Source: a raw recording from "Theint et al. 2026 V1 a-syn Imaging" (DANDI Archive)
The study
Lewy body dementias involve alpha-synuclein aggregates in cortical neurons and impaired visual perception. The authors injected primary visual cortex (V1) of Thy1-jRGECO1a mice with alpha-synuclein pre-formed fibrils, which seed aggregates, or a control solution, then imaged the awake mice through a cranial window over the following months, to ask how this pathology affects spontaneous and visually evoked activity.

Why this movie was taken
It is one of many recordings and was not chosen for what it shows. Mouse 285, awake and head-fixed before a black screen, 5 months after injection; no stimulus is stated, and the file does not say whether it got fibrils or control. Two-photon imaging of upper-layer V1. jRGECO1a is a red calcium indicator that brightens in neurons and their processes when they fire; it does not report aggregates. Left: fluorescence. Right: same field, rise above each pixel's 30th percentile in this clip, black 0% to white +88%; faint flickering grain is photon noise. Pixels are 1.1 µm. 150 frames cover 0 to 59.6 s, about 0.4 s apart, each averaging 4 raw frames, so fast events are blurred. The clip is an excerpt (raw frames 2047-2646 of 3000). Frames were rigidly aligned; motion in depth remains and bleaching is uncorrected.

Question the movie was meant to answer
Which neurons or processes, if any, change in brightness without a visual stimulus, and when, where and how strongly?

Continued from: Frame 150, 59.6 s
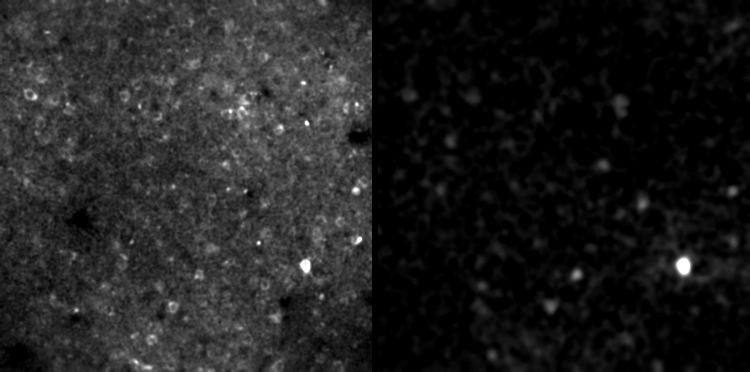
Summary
Excitatory neurons in upper-layer V1 keep firing without a stated stimulus, probably through recurrent, thalamic and arousal-related input. When a neuron spikes, calcium enters and jRGECO1a brightens, then dims as calcium is cleared. Here firing was sparse, and the active set changed within a second or so. Scattered neurons flared from 0.8 s. Near-silent spells (deepest at 17.2, 27.2 and 40.8 s, when neuropil fell 9–12% below rest) alternated with brief co-active episodes, notably around 22.8–24.4, 29.2–30.0, 34.0, 37.6–38.8, 49.2, 53.6 and 56.0 s. The fullest was at 24.4 s, and neuropil peaked at 38.4 s, about 16% above rest. Neuropil and the number of active somata rose and fell together, which fits shared drive. Resting rings and compact specks kept nearly the same contrast throughout, so depth movement is not the main cause, though small shifts cannot be excluded.

Some neurons recurred: the upper-central neuron at 22.8, 24.0, 38.4 and 53.6 s, a lower-left one at 0.8, 22.8 and 34.0 s, the vessel-side neuron at 7.6, 30.0 and 37.6 s, and the upper-right neuron at 34.0, 41.6 and 53.6 s (the "triangular" soma). A lower-right neuron burst most strongly, at 59.6 s.

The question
Largely answered for strong events. Scattered individual somata across the field rise without a stated stimulus, and many reach or near the display ceiling (+88%), usually for one to a few frames; the largest averaged over a soma are about +120 to +150%. The clearest are the upper-left pair (22.4–24.8 s), upper-central neuron (24.0, 53.6 s), left-edge neuron (24.4–26.0 s), upper-right neuron (33.6–34.0 s) and lower-right neuron (59.6 s), the last while neuropil stays at rest. After a burst a soma typically loses about half its rise in 0.4 s, which fast jRGECO1a clearance allows (half-decay under 0.2 s in Thy1 mice [PMC6181368]). Thin processes, probably dendrites, light up at 22.8, 38.0, 47.6–49.2 and 53.6 s. The weakest rises remain uncertain. Spike counts cannot be read from these signals, and with unknown treatment and one animal, no effect of synuclein can be inferred.

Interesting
1. Two neighbour pairs often fire together. The upper-left pair rose together at 22.4 and 24.4 s, the lower cell peaking a frame later, but the lower led at 34.0 s. The upper fired almost alone at 1.2, 30.0 and 53.6 s. Their correlation (about 0.5) exceeds every time-shifted control but rests mostly on one episode. A left-edge neuron and its lower-left neighbour are more tightly linked (about 0.8), also through few episodes. Confidence is moderate for co-recruitment, low for shared wiring. Longer, faster recordings with shuffled controls, then paired patching, could test this.

2. Co-active episodes with neuropil may reflect arousal or movement. Neuropil in V1 is coherent over at least 200 µm [PMC5519560], as it largely was here, though it split between upper and lower field at 43.2 s. It slightly preceded somata at 55.2 s, which could be input arriving before spiking, but overall no lead is detectable at 0.4 s sampling. Simultaneous pupil, running and volumetric imaging with a calcium-insensitive marker would separate these explanations.

3. Several compact specks, such as two right of centre, stay bright but show little rise. They could be lipofuscin or jRGECO1a accumulated in lysosomes, as reported for this indicator [PMC4846379] and for Thy1-jRGECO1a lines [PMC6181368]. I am fairly confident that these particular specks are not firing somata, but unsure what they are. Spectral imaging and post-mortem LAMP1 and phospho-synuclein staining, compared between fibril and control mice, would identify them.

